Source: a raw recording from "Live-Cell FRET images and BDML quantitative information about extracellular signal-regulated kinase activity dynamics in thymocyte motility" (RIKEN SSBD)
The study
The authors use two-photon imaging of T-lineage cells carrying a nuclear FRET biosensor for ERK activity (Lck-EKAREV-NLS mice), in a lymph node in a living mouse, an explanted thymic lobe and thymic slices. In overlay experiments, sorted double-positive, CD4 or CD8 single-positive thymocytes, with or without a MEK inhibitor, are seeded onto unlabelled slices.

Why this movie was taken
It is one of several overlay recordings made to compare motility with and without MEK inhibition; controls were filmed on other dates. CD8 single-positive thymocytes had U0126 (10 µM, 15 min) before seeding onto a living C57BL/6 slice and were imaged within 5 h. Region: medulla according to the paper, cortex in the archive title. Green is CFP + FRET, magenta red-channel autofluorescence, blue probably collagen second harmonic (channels inferred). Labelled cells are few, possibly dim, smooth green discs about 5-7 µm across. White or magenta bodies (dendritic cells according to the paper) and green specks are inferred host autofluorescence. Colour and brightness do not report ERK activity. Maximum projection of 10 planes, 3 µm apart; 40 frames, about 33 s apart, 0-21.4 min; field 145 µm wide. Cells can enter or leave in depth; tissue and focus drift are uncorrected.

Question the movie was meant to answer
How, if at all, do MEK-inhibitor-treated CD8 single-positive thymocytes move within the slice?

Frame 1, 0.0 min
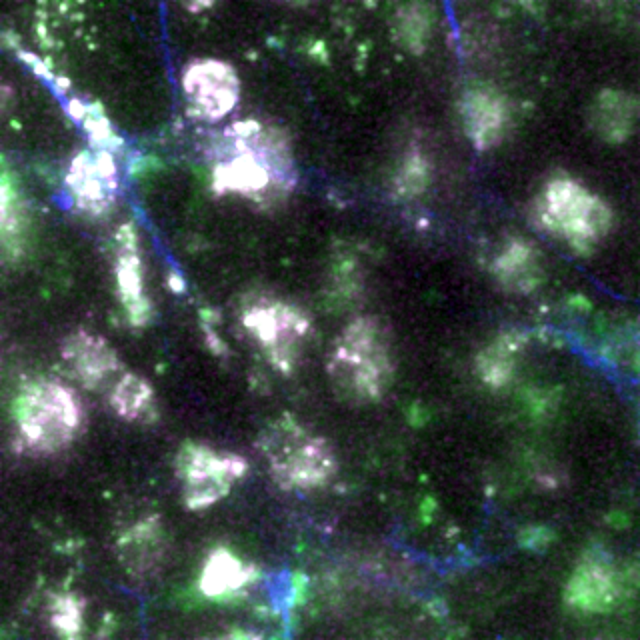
This is a living thymic slice seeded with a few CD8 single-positive thymocytes, whose nuclei carry the EKAREV-NLS biosensor. In the medulla, such cells normally crawl by actomyosin contraction, guided by chemokines such as CCL21 acting through CCR7, and pause to scan dendritic and epithelial cells for self-peptides. Strong TCR signalling activates ERK through MEK and often accompanies arrest. U0126 blocks MEK, so the experiment asks whether these cells still crawl, and how, when ERK activation is suppressed. If ERK restrains crawling, treated cells might move more freely, but that needs the matched controls.

Host cells dominate the view. Large granular bodies, about 10-16 µm across, emit in both the biosensor and red channels, as expected of autofluorescent dendritic cells or macrophages loaded with lysosomal material. Fine fibres, probably collagen along vessels or septa, cross the tissue, and the dark spaces are probably packed with unlabelled host thymocytes. The seeded cells are hard to find: two small, dim discs in the lower half, near 5-7 µm, are the best candidates. Both carry a weak red signal that a nucleus holding only EKAREV-NLS should lack, and the lower one is lobed, so they may be host granules that share the channel. One frame cannot show motility, and brightness here does not report ERK activity or confirm MEK inhibition.

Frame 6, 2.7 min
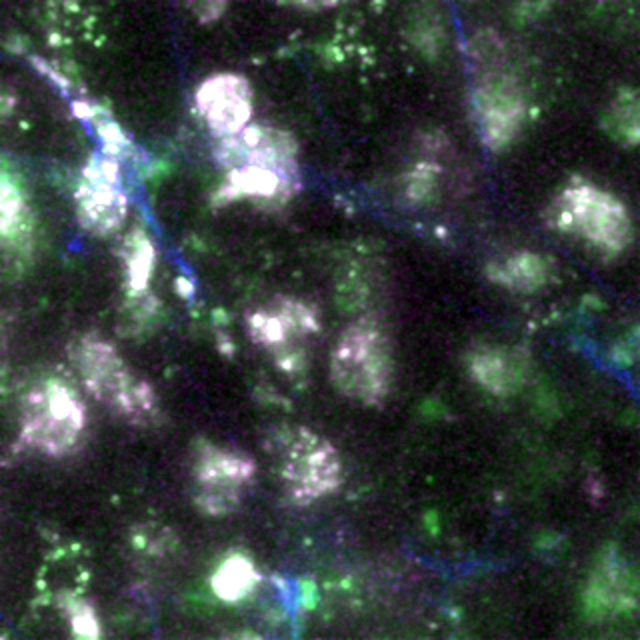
The candidate CD8 thymocytes make little progress through the tissue, while the host cells keep changing shape around them. The clearest dim disc, in the lower-central tissue, shifts about 4 µm, but collagen fibres and host cells shift by a similar amount, so at most about 3 µm is left as its own movement. Medullary thymocytes often crawl near 10 µm/min in other work, which would have carried it more than 20 µm. It may be pausing on a host cell, confined, unhealthy, or a host body rather than a seeded cell. MEK inhibition cannot be credited with this stillness, and it is too early to call it arrest.

The host cells look alive: the elongated cell beside the fibre becomes more compact, and the very bright lower cell rounds up while keeping a thin process toward nearby collagen. Probably their actin cortex is remodelling as they probe neighbours. At lower left, granules now ring a dark centre, perhaps an unlabelled nucleus, though a depth shift could also reveal it. A compact body seen only in the presumed second-harmonic channel slides about 8 µm along the granular cell beside the left fibre by 1.6 min, then stops. Anchored collagen should not do that, so it may be a fragment, a fibre crossing the imaged depth, or a host cell.

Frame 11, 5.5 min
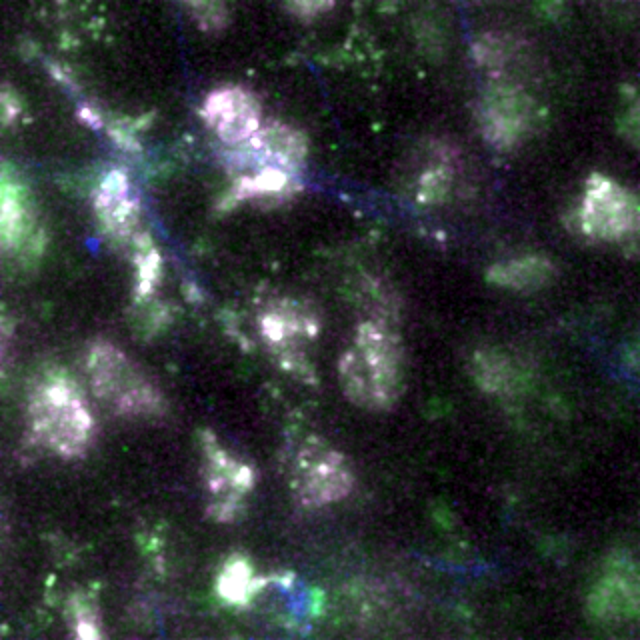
The candidate CD8 thymocytes still show no sustained crawling. Two dim discs in the lower half, one in the centre and one just below it, shift only about 1-3 µm over 2.7 min, no more than neighbouring host cells and collagen. Such residual motion could be passive tissue movement, so it fits a paused or confined cell, or a host body mistaken for one. Both discs fade as collagen dims too, which suggests a depth shift rather than departure, and says nothing about ERK.

Host cells are more active. One granular cell in the lower tissue changes from a broad body to one with a tapered tip by 3.8 min, and keeps it, probably through actin-driven protrusion. The very bright cell below it stays in place, but its process toward the collagen is more conspicuous at the end. This resembles the in-place probing known for dendritic cells and macrophages. The granule ring at lower left breaks up, so the nucleus suggested earlier remains unconfirmed.

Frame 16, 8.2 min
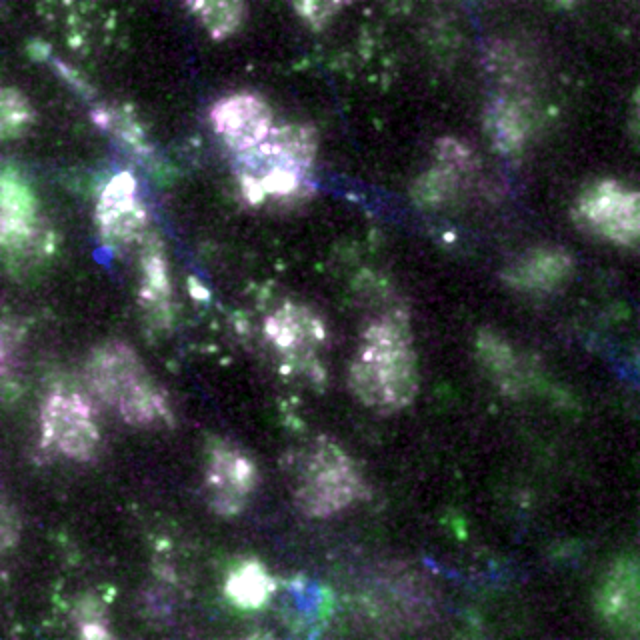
A small, smooth disc is the first good candidate for a crawling CD8 thymocyte. It shows against collagen in the lower tissue at 6.0 min and has left it by 7.1 min, about 8 µm away once tissue drift is removed, or roughly 7 µm/min. At 7.1 min it is about 3-5 µm across and carries biosensor signal without measurable red, as expected of an EKAREV-NLS nucleus. Actomyosin contraction probably drives it between the unlabelled cells. It is barely visible at 7.7 min and lost at 8.2 min, perhaps in depth, so this is still a short sighting. The older lower candidate behaves differently: it moves about 4 µm, but collagen and host cells move about 3 µm the same way. It is uneven, lobed and weakly red, more like host autofluorescent granules.

The host phagocyte-like cells are mostly pulling in. In the upper cluster, a tapered process shortens from 6.0 min and by 7.1 min has become a compact bright lobe, probably as actomyosin retracts it and gathers its granules. The tapered cell in the lower tissue also loses its tip, while the very bright cell's process toward collagen thins to a faint strand without disappearing. Meanwhile, a dim cell to the right becomes more elongated. Such local extension and withdrawal fits probing in place and suggests the tissue remains active.

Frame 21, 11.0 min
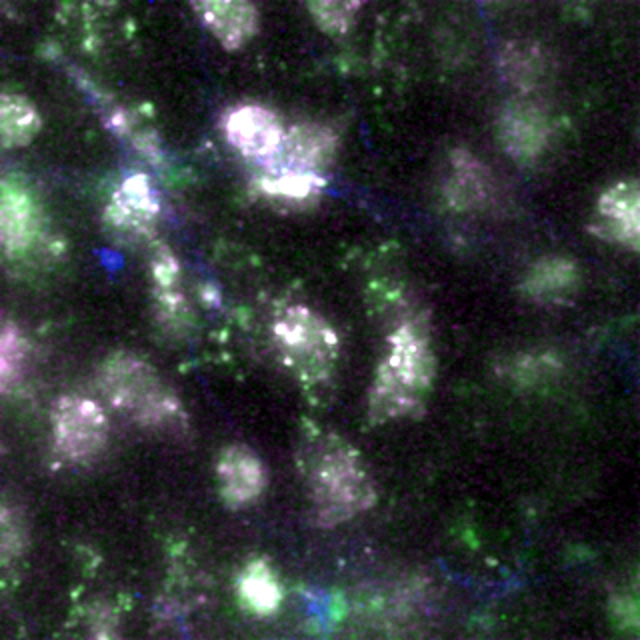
A CD8 thymocyte is probably crawling through the lower tissue. A smooth disc, about 3-5 µm across and again without red signal, shows at 8.8 min in a dark space about 14 µm beyond where such a disc was last clear at 7.1 min, and by 9.9 min it has gone about 7 µm farther from the collagen. If it is one cell, it covered about 21 µm in 2.75 min relative to the tissue, nearly 8 µm/min, close to the usual speed of medullary thymocytes. That would mean a U0126-treated cell can still drive actomyosin crawling, although ERK suppression is not measured. The gap near 8.2 min leaves two cells possible. Its last clear step is slower, about 4 µm/min, and it is lost by 10.4 min; pausing and leaving the imaged depth would look alike. The lower candidate only follows the tissue around it and remains a small uneven clump, probably host granular material.

The host phagocyte-like cells keep reshaping in place. In the upper cluster, the granule-filled lobe flattens by about 9.3-9.9 min into a band along the cell's lower edge, roughly 15 µm long, and stays that way. The cell is probably spreading this part against a neighbour or the nearby collagen, with its actin cortex redistributing the lysosome-like granules. A granular cell in the lower tissue becomes more compact and rounded. The dim elongated cell on the right shortens by 9.9 min, then becomes faint and broad; a change in depth may contribute.

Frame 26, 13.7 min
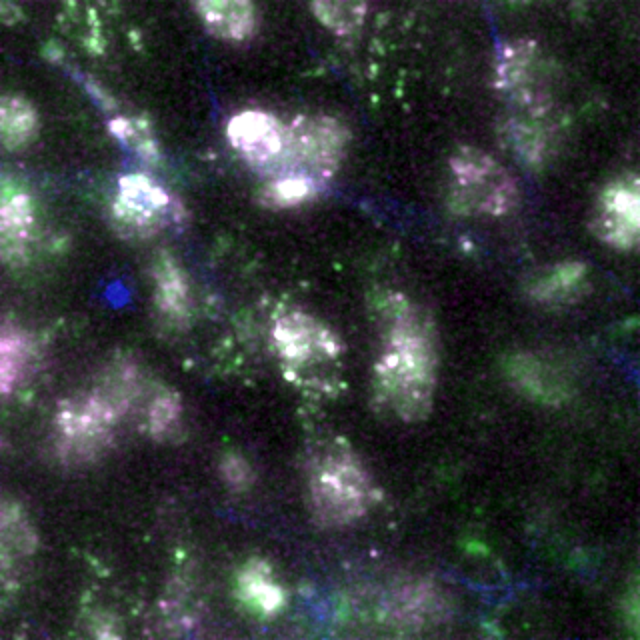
The host phagocyte-like cells are again gathering in what they had spread. In the upper cluster, the granule-filled band shortens from about 15 to 8 µm, mostly between 11.5 and 12.1 min, and is compact by 13.2 min, so its flattening was temporary; actomyosin probably pulls the granules inward. On the right, a rounded cell draws out a tapered end by 13.2 min. A rounded granular cell in the lower tissue fades and shrinks in place while others at upper right become clearer, which suggests cells passing in and out of the imaged depth rather than death.

No convincing CD8 thymocyte crawls in this interval; the lower candidate stays a small, irregular clump. The compact body seen only in the presumed second-harmonic channel beside the left fibre travels again, about 8 µm by 13.2 min, then stops, while its neighbours shift only 1-2 µm. Repeated travel is odd for anchored collagen: it may be a dragged fragment, an oblique fibre crossing the imaged depth, or a motile host cell. Without biosensor signal, it cannot be counted as a seeded cell.

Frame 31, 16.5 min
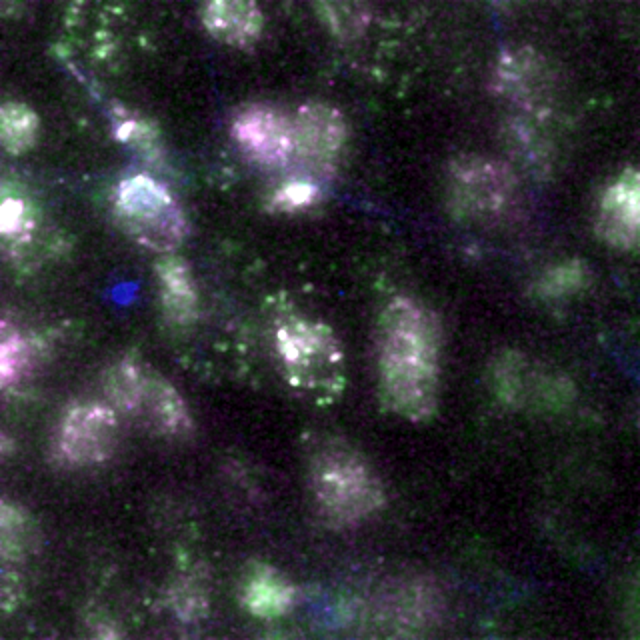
No CD8 thymocyte can be seen crawling, and the host phagocyte-like cells mostly hold their positions while signal drops across the tissue. In the upper cluster, the brightest lobe dims abruptly between 14.8 and 15.4 min, losing more biosensor-channel than red signal, while the compact band below it persists. Because the whole field dims by 15.4-15.9 min, the imaged depth has probably shifted, showing a part of the cell with different lysosome-like contents; this does not report ERK. The tall cell right of centre also loses its bright granules by 15.9 min but keeps its outline, so it has not left.

Beside the left fibre, a host cell shows a rim-bounded lower portion by 16.5 min, either spreading or newly in focus. The lower candidate clump fades almost to nothing without moving by 16.5 min, as does a small host cell in the lower-central tissue, again favouring a depth change over departure. The compact body seen only in the presumed second-harmonic channel now moves just 1-2 µm, like its neighbours, so its second bout of travel has ended.

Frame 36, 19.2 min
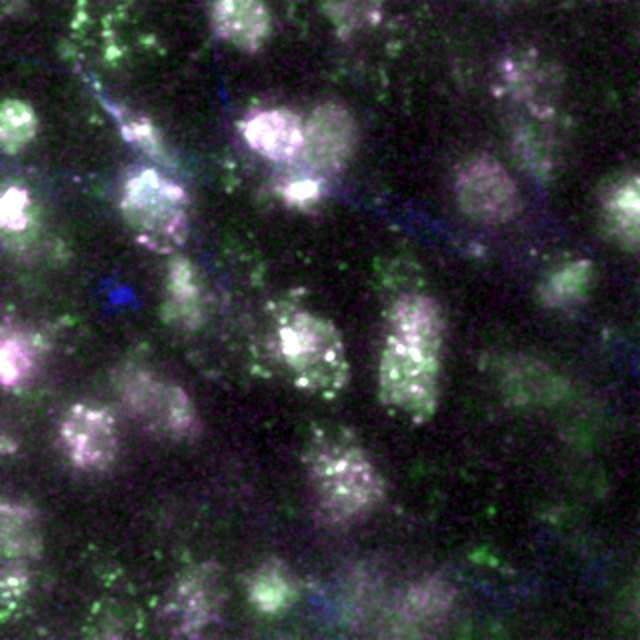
The host phagocyte-like cells keep their places while bright granules return inside several of them. The tall cell right of centre regains granules by 17.0-17.6 min, the lower-central cell by about 18.1 min, and the brightest lobe of the upper cluster recovers its biosensor-channel signal over the same period. Recovery in several separate cells favours a shared depth shift over coordinated lysosome movement. The very bright lower cell shows a thin process toward collagen at 17.0-17.6 min, so it is still probing in place or that process has returned to focus. The central granular cell does look different inside: separate spots along one edge become a denser patch, perhaps lysosome-like vesicles clustering, though depth could contribute.

No CD8 thymocyte can be seen crawling in this interval. The lower candidate clump returns from 17.0 min in the place where it faded, stays within about 2 µm and breaks into uneven specks, more like host granules than a smooth EKAREV-NLS nucleus. Its persistence in place shows that a body can vanish here by depth alone. The second-harmonic-only body varies in size without travelling further.

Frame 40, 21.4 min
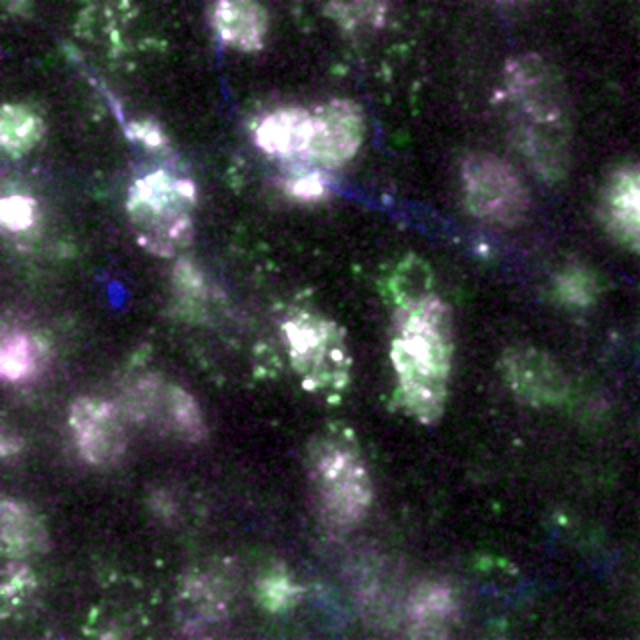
A host cell at the upper end of the tall granular cell gathers its scattered biosensor-channel granules into a ring about 10 µm across. They collect on one side by 20.3-20.9 min and surround a dark centre of about 5 µm only in the last frame, at 21.4 min. These are probably autofluorescent vesicles packed around an unlabelled nucleus, or around an unlabelled thymocyte that the cell is touching or engulfing. A shift in depth could also reveal such a ring. A nucleus filled with EKAREV-NLS would look the opposite, bright inside.

In the tall cell, separate granules become a denser central patch, perhaps clustering lysosomes. The bright lower cell again shows a short process toward collagen from 20.9 min, fitting repeated probing in place.

The lower candidate ends as an arc of specks, strengthening its identification as host material. No CD8 thymocyte can be seen crawling in these last minutes. An empty view is not evidence of arrest, because a seeded cell may simply lie outside the imaged depth.

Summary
Living host cells dominate this thymic slice. They are probably dendritic cells or macrophages, seen through autofluorescent, lysosome-like granules, with fine collagen fibres between them and presumably unlabelled thymocytes in the dark spaces. Seeded CD8 thymocytes should appear as smooth EKAREV-NLS nuclei without red signal, moved by actomyosin-driven crawling. One probable example crosses the lower tissue between 6.0 and 9.9 min.

The host cells mostly stayed in place while reshaping, probably through actin-driven extension and actomyosin retraction. The very bright lower cell's process toward collagen was longest near 5.5 min, thinned to a strand by 8.2 min and showed again at 9.9, 17.0 and 20.9 min. In the upper cluster, a tapered process collapsed by 7.1 min, its granules flattened into a band by 9.9 min, and the band was compact again by 13.2 min. Granules faded in several cells around 15-16 min and returned by about 18 min, favouring a shared depth shift. By 21.4 min, granules ringed a dark centre above the tall cell. The whole tissue also drifted about 11-13 µm, so only motion relative to neighbours counts.

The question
The movie gives a partial answer from one probable cell. A smooth disc, about 3-5 µm across when clear of collagen and without measurable red, left the collagen in the lower tissue after 6.0 min and was about 27 µm away by 9.9 min. That is about 7 µm/min net, after drift is removed, so crawling persisted after U0126 treatment. Confidence is moderate: the disc is dim, and a gap near 8.2 min means two cells could be involved. In another recording of the same treatment, brighter red-free discs crawl at roughly 7-11 µm/min, which supports the identification. The two discs first suspected moved only with the tissue. The lower one is lobed and weakly red, fades and returns in place, and ends as an arc of specks at 21.4 min, so it is probably host granules; the central one fades and stays ambiguous. Nothing here shows arrest. One short track cannot show whether MEK inhibition changes speed, which needs many cells and matched controls, and ERK suppression was not measured.

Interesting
1. Two upper-cluster host cells change from a stacked to a side-by-side arrangement between 0 and 21.4 min while remaining close. They may be sliding along a shared contact. Confidence is moderate for the rearrangement but low for real contact, because the projection hides depth. Membrane labelling and full z-stacks would test it.

2. The granule ring above the tall cell at 21.4 min could surround an unlabelled nucleus or an engulfed thymocyte. Confidence is moderate that the ring is real, as it is complete in only one frame, and low for its cause. A DNA dye, a lysosome marker and labelled host thymocytes would separate these, and cleaved caspase-3 staining would show whether any enclosed cell was dying.

3. A compact body seen only in the presumed second-harmonic channel moves about 8 µm relative to its neighbours by 1.6 min and about 8 µm again between 11.0 and 13.2 min. It could be collagen pulled by a cell, an oblique fibre crossing the imaged depth, or a motile host cell with its own emission. Confidence in the displacements is moderate, in the cause low. Finer z-stacks, a collagen probe, an emission spectrum and actomyosin inhibition would help separate these.

